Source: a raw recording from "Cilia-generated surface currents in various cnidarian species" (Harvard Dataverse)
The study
The authors examine cilia-generated surface currents across cnidarians (corals, anemones, corallimorpharians, zoanthids, octocorals, hydrozoans and medusozoan groups), using fluorescent beads to trace water movement along the body surface. There are usually three specimens or colonies per species; no treatments or controls are recorded.

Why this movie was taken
It is one of three C. viridis recordings described here. This corallimorpharian is a skeleton-free polyp with knob-tipped tentacles around an oral disc (general knowledge). A concentrated suspension of 63-75 µm beads was applied to the live animal, at an unrecorded time. Magnified colour video, red fluorescence lighting: beads are bright dots, clumps or clouds, and discs when out of focus. Tissue and background tints depend on lighting; no tissue stain is recorded and cilia are not labelled. Orientation is unknown; the round black border is the edge of the optics. About 11 µm/pixel (inferred). 300 frames, 0.1668 s apart, 0.0 to 49.9 s of a 79 s video, one frame in 5 kept. Beads can also move by sinking, leftover flow or the animal's own movements, and can stick in mucus; whole-view shifts and focus or brightness changes can come from the camera or operator.

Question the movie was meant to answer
Do the beads move along the polyp's surface, and if so where, in what direction and how fast?

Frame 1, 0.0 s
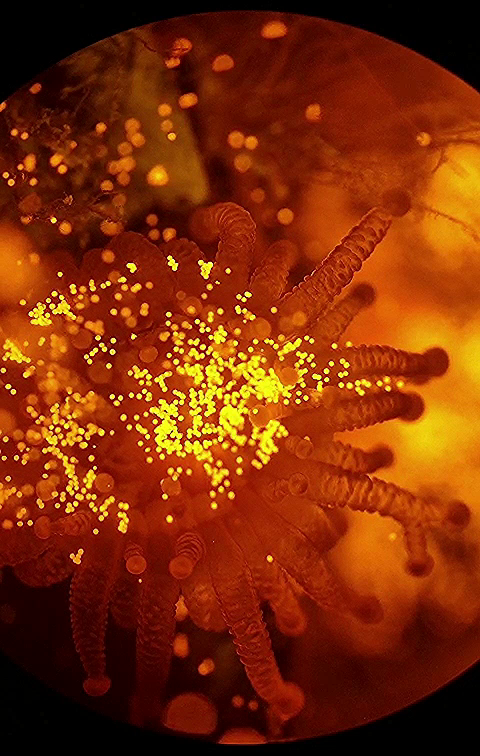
This *Corynactis* polyp is open and extended, with its oral disc exposed and ringed by tentacles that each end in a knob, the acrosphere. In corallimorpharians generally, acrospheres are packed with stinging cells, while muscle acting against fluid in the gut cavity extends and bends the tentacles. The cross-ridges along the shafts here are probably folds or stinging-cell batteries in a partly contracted body wall. Most tentacles reach outward and one is hooked over, so the animal is relaxed rather than withdrawn, although it may already be responding to the beads.

In many anthozoans, ciliated epidermal cells drive water and mucus over the disc, carrying particles toward the mouth to be eaten or toward the margin to be shed. The beads test whether this polyp does so, and in which direction. They lie most densely over the disc, with further patches across the disc and tentacle bases and a few along one tentacle, while most shafts are nearly bare. Sharp beads probably rest on or near the tissue, some clumped perhaps by mucus; blurred ones lie at other depths. This pattern may only record where the suspension landed, and the mouth cannot be identified confidently, so a single frame cannot show ciliary transport.

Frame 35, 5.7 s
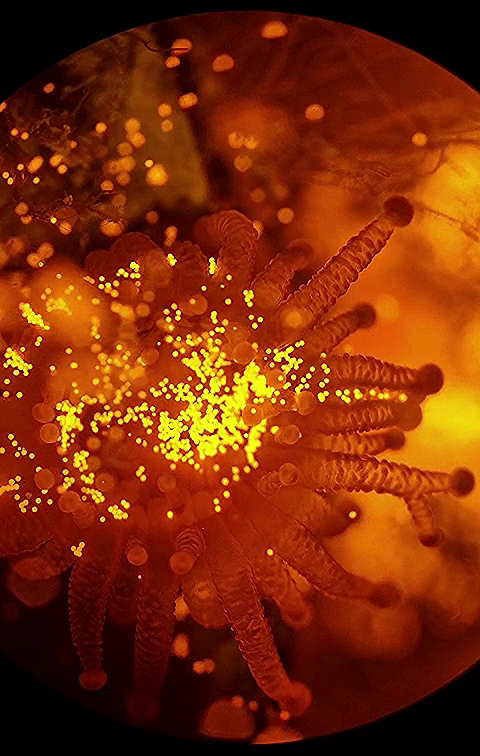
The polyp is already gathering beads toward the middle of its disc while its tentacles begin to move. Between a side patch and the main mass, several sharp beads travel 0.4-0.65 mm discward at about 0.1 mm/s (inferred scale), passing acrospheres that stay put. Background beads hold nearly still, so this is not a camera shift. Cilia driving surface water or mucus would do this, but the fastest beads come from one side and some blurred beads there are drifting the same way, perhaps still settling, so leftover flow from bead delivery could help carry them. Beads on the opposite flank shift inward only slightly.

The main mass becomes denser, while the side patch thins toward it and forms a chain bridging the gap. Clumps at the tentacle bases and the row along one shaft shift only slightly, as if held by mucus or tissue. A disc that contracts or cups would crowd its beads too, but would also move the acrospheres.

Neighbouring tentacles on one side swing toward each other. Longitudinal muscle shortening on one side of a fluid-filled tentacle could bend it this way, as an early response to the beads or as spontaneous flexing.

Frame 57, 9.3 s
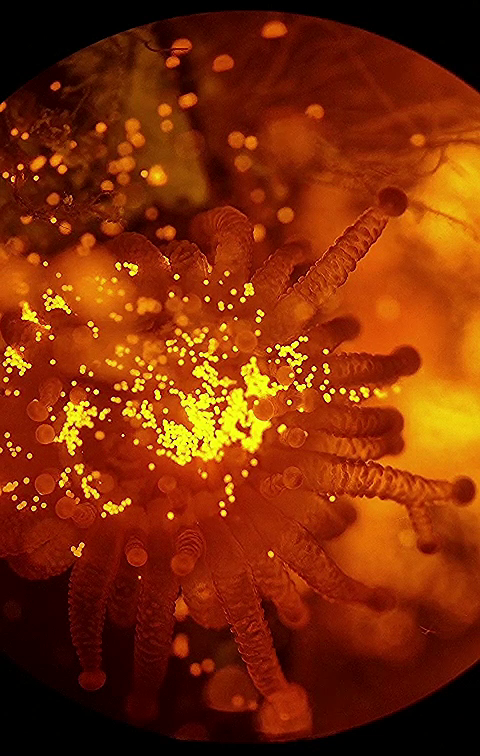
The polyp keeps pulling in its tentacles on the side that was already bending, probably by longitudinal muscle shortening. Several of these shafts become shorter while those on the adjoining side hardly move, so this is local flexing rather than whole-animal withdrawal. One shaft lifts away from the bead row along its edge. The row stays nearly in place, so those beads are probably held by a mucus strand or a neighbouring surface rather than fixed to that shaft.

The main bead mass tightens further and the side patch compacts into its own clump. Their bridge breaks into scattered beads, but these keep travelling inward, about 0.3-0.4 mm at 0.1 mm/s by the inferred scale. Gathering therefore includes continued surface transport of single beads as well as local clumping by mucus. Two clumps at the tentacle bases gradually disappear behind closing tissue. One isolated bead over the water between two tentacles drifts steadily discward at a similar speed, roughly 0.1 mm/s, and comes up against a shaft, while another on a nearby shaft stays put. Cilia, residual flow or the moving tentacle could carry it.

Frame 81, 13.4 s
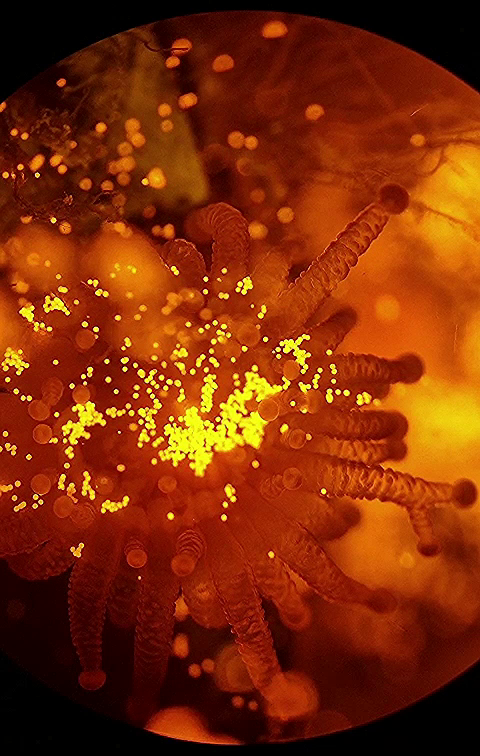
The polyp continues to draw beads inward, both on its disc and along a row between two tentacles. On the disc, single beads leave the side clump and cross about 0.4 mm toward the main mass, near 0.1 mm/s at the inferred scale, and a string on another flank moves about 0.3 mm into it at 0.08 mm/s. Nearby sharp acrospheres and a clump at the tentacle bases hold their place. Movement from more than one side past still tissue fits cilia driving surface water or mucus better than contraction of the disc.

The row's outer end also shifts discward by about 0.3 mm, roughly 0.08 mm/s, although the tentacle tips beside it scarcely move. Tentacle shortening alone explains this poorly. Cilia pulling a mucus strand would fit, though a recoiling strand or leftover flow would too. The row, almost stationary before, is evidently not firmly anchored.

On the opposite side, blurred rounded bodies, probably acrospheres lifted toward the lens, hide a tentacle and some beads, so beads disappearing there need not mean capture. Other tentacles barely move, so flexing remains local. No mouth opening is visible, although a faint glow shows beside the mass.

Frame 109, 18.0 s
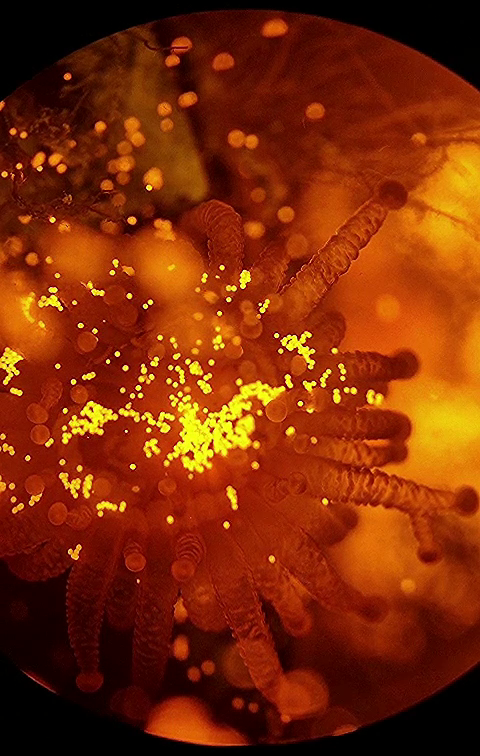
The polyp keeps concentrating beads in the middle of its disc while material nearer the margin slips outward. A loose string of beads travels 0.3-0.4 mm inward, roughly 0.09 mm/s at the inferred scale, and merges with the main mass, which also draws in its side lobes. The side clump stretches about 0.1 mm toward it, with beads lining up between them again. Several clumps on the clump side shift slightly outward with neighbouring acrospheres, so tissue is probably carrying them. Contraction of the whole disc would pull both inward, so it fits poorly, and ciliary or mucus transport at the centre fits better. Visible beads on the inner disc begin to thin out from about 16 s, by under a tenth so far; this could be closer stacking or the first beads sinking at the mouth, which is not itself visible.

The bead row on the opposite side has reversed: its outer end moves outward by roughly 0.15 mm, undoing about half its earlier shift. An elastic mucus strand tugged by flexing tentacles fits this better than steady ciliary pull.

One short tentacle near the row draws in further. Another, beside the hooked tentacle, is progressively covered by a blurred acrosphere, so it need not have withdrawn.

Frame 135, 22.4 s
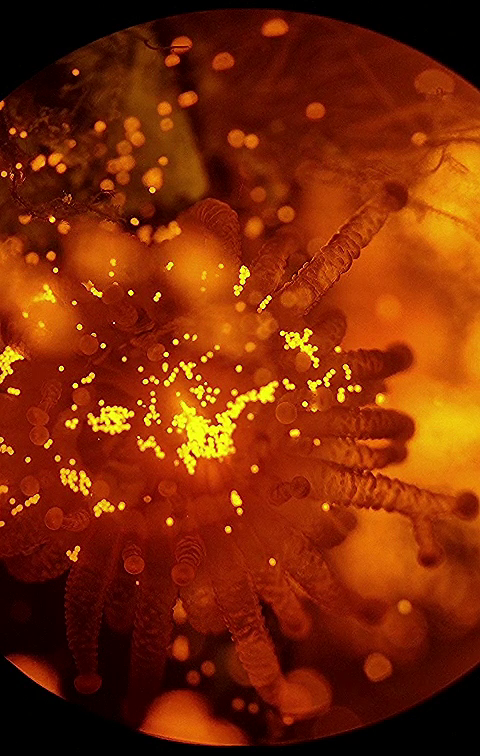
The polyp now draws the side clump and streams of single beads toward the disc centre, and is probably starting to swallow them. The clump travels about 0.25 mm (roughly 0.06 mm/s at the inferred scale) while in-focus acrospheres beside it barely move. From another flank, single beads run 0.4-0.6 mm into the mass at 0.12-0.15 mm/s. The line of beads linking clump and mass breaks up, so tension along it probably isn't the pull; cilia moving mucus-bound and loose beads fits well.

The main mass narrows as its outer flank pulls in, leaving a thinner arm. Despite the arrivals, bead cover on the inner disc falls by about a sixth, with no matching spread outward, and a diffuse glow grows beside the mass, as if beads now lie beneath translucent tissue. The mouth is probably under this spot, though local sinking or stacking of beads would also hide some, and no opening is visible.

On the opposite side, part of the bead row slips slightly farther outward, so transport is not uniformly inward. Raised, blurred acrospheres swing across the disc by a similar distance to the clump, hiding more beads; tentacle-driven water flow therefore remains another possible cause.

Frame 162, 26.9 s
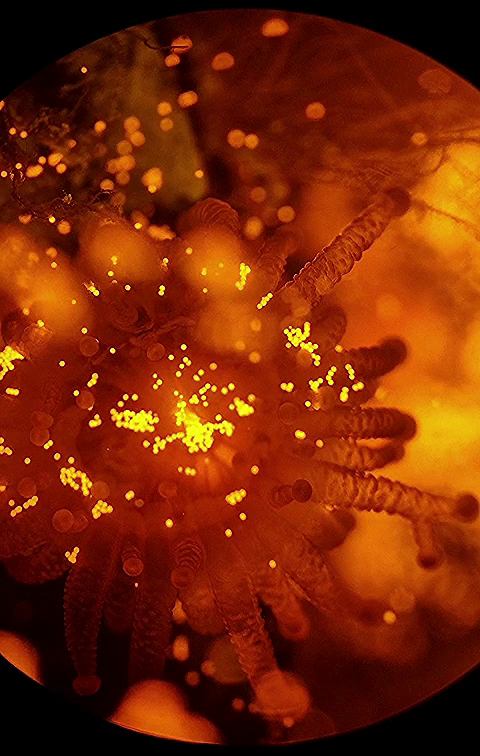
The polyp is now gathering beads toward one point on its disc from opposite sides and probably swallowing them there. The side clump moves about 0.3 mm toward the centre (roughly 0.07 mm/s at the inferred scale) while the main mass's thin arm draws in from the other side. By 24.7 s the arm's tip has broken off as a separate clump, yet it keeps moving inward, about 0.4 mm in all, so it isn't simply hauled in by the bead chain. On a third side single beads also run inward, 0.4-0.6 mm at 0.09-0.14 mm/s. Neighbouring in-focus acrospheres and clumps nearer the margin hardly move.

A single tentacle-driven current would not readily produce this convergence, so I now give that less weight. Cilia moving surface water and mucus-bound beads fits well; contraction of the disc would have moved the acrospheres too. Bead cover on the inner disc drops by about a third even as beads arrive, while the glow in the tissue around the mass strengthens. Both fit beads passing through the mouth and shining up through the translucent disc, better than simple stacking, although the opening itself is still hidden beneath the mass. Pale sectors between folds appear at its edge, probably tissue lit from below.

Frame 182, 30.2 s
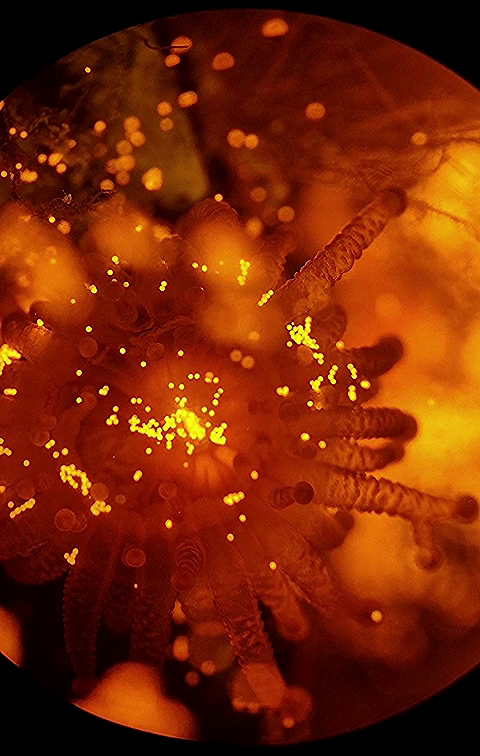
The polyp is now bringing beads in from all around its disc centre, with many followed singly. One isolated bead, just inside the tentacle ring, travels steadily inward about 0.3 mm (near 0.08 mm/s at the inferred scale), while acrospheres and another bead close by stay put. Two more beads nearer the centre close in on the mass from that side. Movement past still tissue, without a visible chain, favours cilia driving a surface water or mucus layer over muscle pulling the whole disc.

The broken-off clump moves faster, about 0.45 mm (0.14 mm/s), and reaches the mass, while the side clump merges into it from across the disc. The pale sectors hold their place as beads clear off them, which weakens the case for local contraction. Despite these arrivals, bead cover on the inner disc falls by about another third, and the mass takes on an elongated, oblique outline like a slit. The glow around it keeps strengthening. Beads are therefore probably sinking through a slit-like mouth beneath the mass, rather than only stacking, though its edges are not yet clear. Clumps near the margin scarcely move, so transport is confined to the inner disc.

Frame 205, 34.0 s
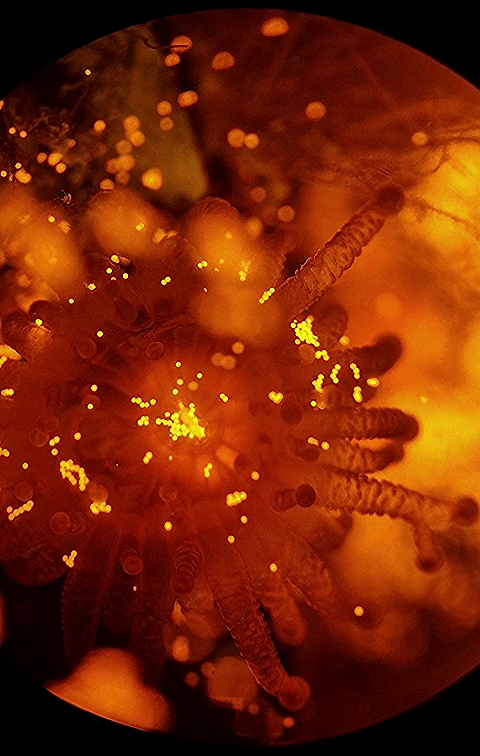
The polyp is swallowing beads through a slit-like opening at its disc centre. From about 33 s the thinning mass reveals an oblique slit, roughly 0.45 mm long at the inferred scale, with a sharp, scalloped rim along one side; behind the rim the beads look duller and blurred, as if they lie deeper, while those still on the disc stay sharp. This is probably the mouth with its ridged lips. Central bead cover falls by about a third in this interval and the surrounding disc glows more strongly.

Delivery continues from the sides. The side arm and the loose arc opposite both close on the slit, and a bead pair nearby travels inward about 0.28 mm (0.07 mm/s) past an acrosphere and clumps that hardly move. Two single beads run in much faster, near 0.2 mm/s, so ciliary or mucus-borne speed evidently varies.

One small clump does the opposite. From about 32 s it moves away from the slit across the pale sectors, about 0.25 mm at 0.13 mm/s. Transport is therefore not inward on every side; a swelling lip may push the clump off, or it may be rejected.

Raised tentacles swing aside, uncovering an extended neighbour, so the polyp remains open while this happens.

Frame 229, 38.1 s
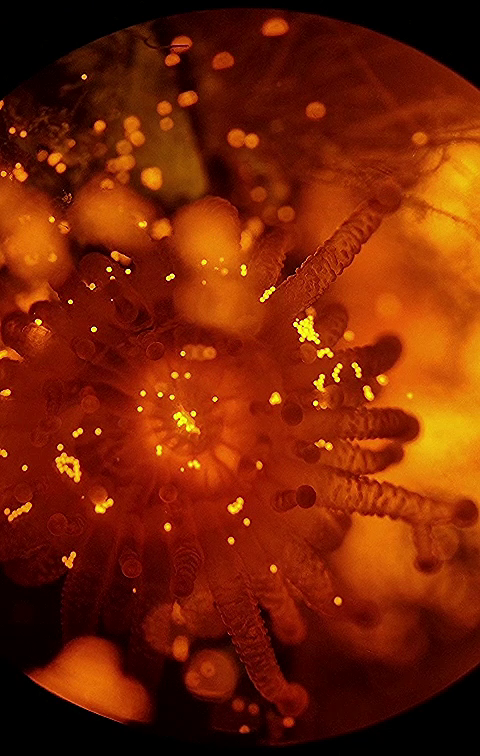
The polyp goes on swallowing, and its mouth slit narrows as the beads inside it sink from view. The central bead cover roughly halves, with no matching spread of beads outward, and the dull, blurred patch behind the scalloped rim shrinks to a thin wedge while beads on the disc nearby stay sharp, so focus loss is unlikely. Around the slit a ring of pale sectors and dark folds is exposed, probably the lips and pharynx folds, with the disc beyond lit from below by swallowed beads. The exact path deeper inside is hidden.

Two single beads speed up as they approach, one from about 0.05 to 0.2 mm/s at the inferred scale. Stronger ciliary flow or inflow near the mouth could explain this, as could release from mucus.

The clump that left the mass stalls on the folds, then from about 36 s turns back, moving obliquely inward about 0.2 mm at roughly 0.1 mm/s. That argues against completed rejection; moving lips or locally varying ciliary flow could explain the detour. A bead pair farther out still creeps inward, about 0.04 mm/s, while clumps near the tentacle bases shift by 0.1 mm or less, one of them outward.

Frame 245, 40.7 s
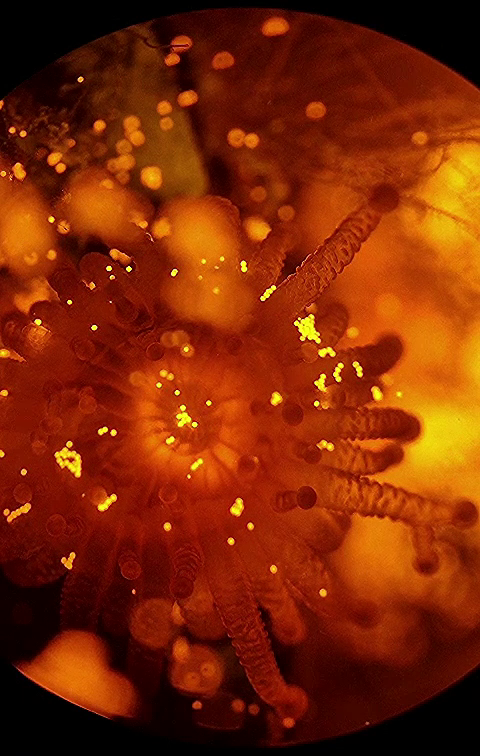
The polyp is still feeding beads toward its mouth, but a small cluster now lingers there and shrinks little, so swallowing has slowed. Two beads from one flank reach the cluster first, running in at about 0.2-0.3 mm/s at the inferred scale. Farther out on that side a single bead and a touching pair behind it travel inward about 0.2 and 0.3 mm (roughly 0.07 and 0.1 mm/s), the pair gaining on the single bead, while the large clump beside them barely shifts. The clump nearer the folds also moves in, about 0.2 mm. Independent speeds suggest beads riding a ciliated surface rather than one contracting sheet.

Transport remains uneven: a few joined beads at the edge of the folds mostly swivel in place, perhaps snagged in mucus.

Beads over the outer tentacles on the opposite side also drift discward, at under 0.1 mm/s, but blurred, raised acrospheres lean the same way, so water movement could carry them. The inward-moving beads across the disc travel against that drift, which supports local ciliary transport.

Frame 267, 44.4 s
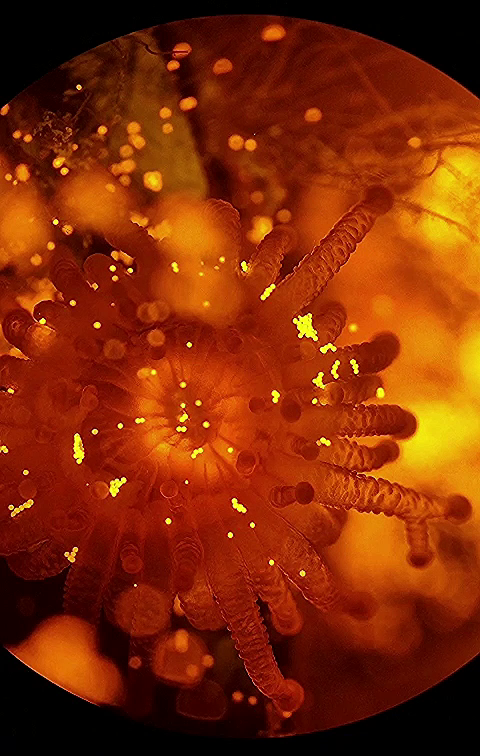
The polyp now recruits heavier material from the outer disc, where clumps had barely moved. After allowing for a slight shrinking of the whole view, the large clump shifts about 0.15 mm obliquely inward and narrows as if rolling or folding. A neighbouring clump leaves the still acrosphere beside it, travels roughly 0.2 mm inward (0.05 mm/s at the inferred scale) and compacts. Both lag behind single beads, as expected if cilia haul mucus-bound aggregates against more drag; freed mucus attachments could explain the late start. My earlier limit of transport to around the mouth was therefore too narrow. Beads nearer the tentacle margin mostly stay put.

On another side, a bead over an outer tentacle moves steadily discward, about 0.08 mm/s, though that tentacle may be carrying it.

At the mouth, the lingering cluster thins to a sparse line among converging folds, mostly by 43 s. At one end of the line a blurred, bead-sized spot appears at about 41.5 s and fades away by 44 s while beads beside it stay sharp. It is probably a bead moving deeper beneath the translucent lip, so slow swallowing continues.

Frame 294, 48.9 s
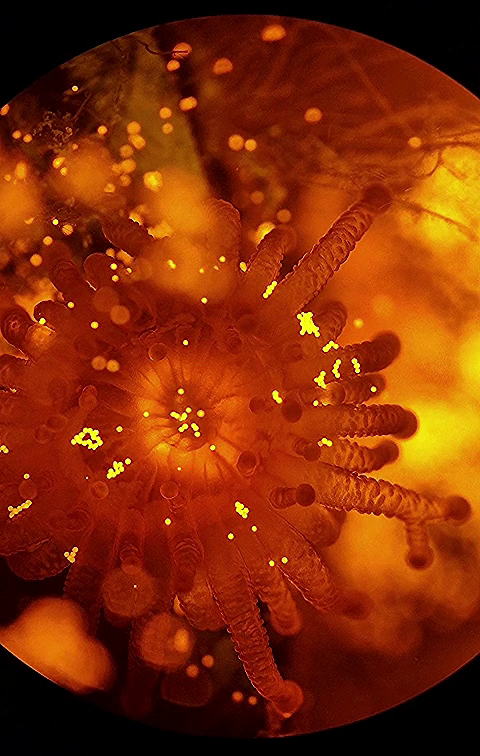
The polyp keeps feeding beads toward its mouth faster than it takes them in: the sparse line among the folds refills into a loose cluster of about ten beads. Beads on one flank advance inward in file by about 0.3 mm (roughly 0.07 mm/s at the inferred scale), while others close in from the opposite flank. Swallowing has slowed but not stopped, because one bead in the slit dims from about 46 s, spreads into a blurred ghost and has almost vanished by 48.9 s while its neighbours stay sharp, as expected of a bead sinking inside.

On the outer disc, the large clump pivots and its folded edge opens out again into the ring-like raft it formed earlier, mostly between 45 and 47 s. Its beads are evidently joined flexibly, probably by mucus, and uneven ciliary pull could fold and unfold them. Its neighbour creeps inward again, about 0.2 mm. Near a tentacle base, one bead moves inward about 0.3 mm toward another that stays put, so transport reaches the margin there, unevenly.

A blurred bead beyond the margin crosses sideways, faster, at roughly 0.2 mm/s. If free in the water, it suggests separate flow at another depth that doesn't readily explain the convergence on the disc.

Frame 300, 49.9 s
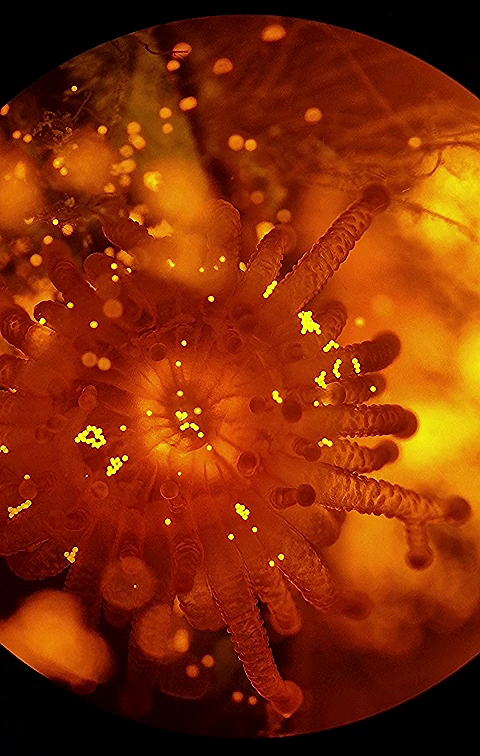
The polyp keeps conveying beads toward its mouth from several sides, while the loose cluster already there tightens slightly. The last trace of the sunken bead fades by 49.4 s but no further bead is clearly seen going in, so this second shows mainly delivery. The ring-like raft and a single bead beside it each slide about 0.05-0.07 mm inward past still acrospheres. Their matching pace, despite very different sizes, weakens my earlier suggestion that clumps lag because of drag; both may ride one mucus sheet.

From 49.4 s a sharp bead emerges beside an inner acrosphere and crosses the inner disc obliquely, about 0.2 mm in half a second (0.4 mm/s at the inferred scale). It probably came from under that acrosphere, and its speed suggests water flowing above the slower mucus layer. Nearer the tentacles another bead glides around the disc at 0.09 mm/s, whereas a blurred pair drifts the opposite way. Currents evidently differ with depth and place, and inward ciliary transport is only one component.

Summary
The polyp gathers particles over its disc, probably by ciliary transport of surface water and mucus, and carries most of them into its mouth. It stayed open throughout while some tentacles flexed and shortened (from 5.7 s), perhaps in response to the beads. Single beads were already streaming inward in the first 6 s, though leftover flow may have helped, and a bead row on one side reversed direction, as if on elastic mucus. Visible beads on the inner disc held steady until about 14-16 s, then fell by nearly nine-tenths by 40 s while more kept arriving from several sides past nearly still acrospheres. Over the same period the disc around the centre glowed increasingly brighter than the rest, as if lit by beads beneath it. From about 33 s a slit with a scalloped rim, probably the mouth, held dulled, sinking beads. Intake slowed after about 39 s and a loose cluster remained at the end, although one bead faded inside the slit at 46-49 s. Delivery reached some outer-disc clumps by 44.4 s. In another specimen's recording a bead mass likewise shrank into a slit as the surrounding disc brightened.

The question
Answered for the disc. Beads move predominantly inward toward the mouth, most traceable beads at about 0.03-0.1 mm/s, a few at 0.15-0.3 mm/s, mostly when nearing the mouth; clumps ranged from 0.05 to 0.14 mm/s. These speeds depend on the inferred scale. The clearest evidence is single beads and clumps converging from several sides past still acrospheres between 18 and 34 s. Transport is uneven: one clump moved outward at about 31-36 s before turning back, some clumps near the margin crept outward, and a bead crossed at 0.4 mm/s near 49.4 s, probably in overlying water. No consistent current along the tentacles is shown. Cilia are inferred, not seen.

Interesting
1. The polyp swallows inert beads, fast from about 16 to 38 s, then leaves most later arrivals on the folds. Sea anemones also swallowed most plain plastic pellets offered to them (PMC12998434). Intake may occur in bouts, or slow once the pharynx is loaded. High confidence in ingestion, low in bouts. Test: film longer from the side, dissect the gut for beads, and compare plain with food-coated beads.

2. A ring-like raft of beads folds edge-on (by 44.4 s), opens again (45-47 s) and later travels at the pace of a single bead. Flexible mucus may carry both as one sheet. Moderate confidence in a mucus link, low in a shared sheet. Test: stain mucus, or loosen it with a mucolytic while checking that cilia still beat.

3. The large clump among the tentacle bases on one side creeps about 0.3 mm outward from 13.4 s to the end, while clumps on the opposite side eventually move inward. Cilia may differ regionally, or the beads may be snagged by mucus or stinging cells and carried by slowly shifting tissue. Low confidence. Test: map ciliary beat with high-speed imaging, and repeat bead delivery on each side.

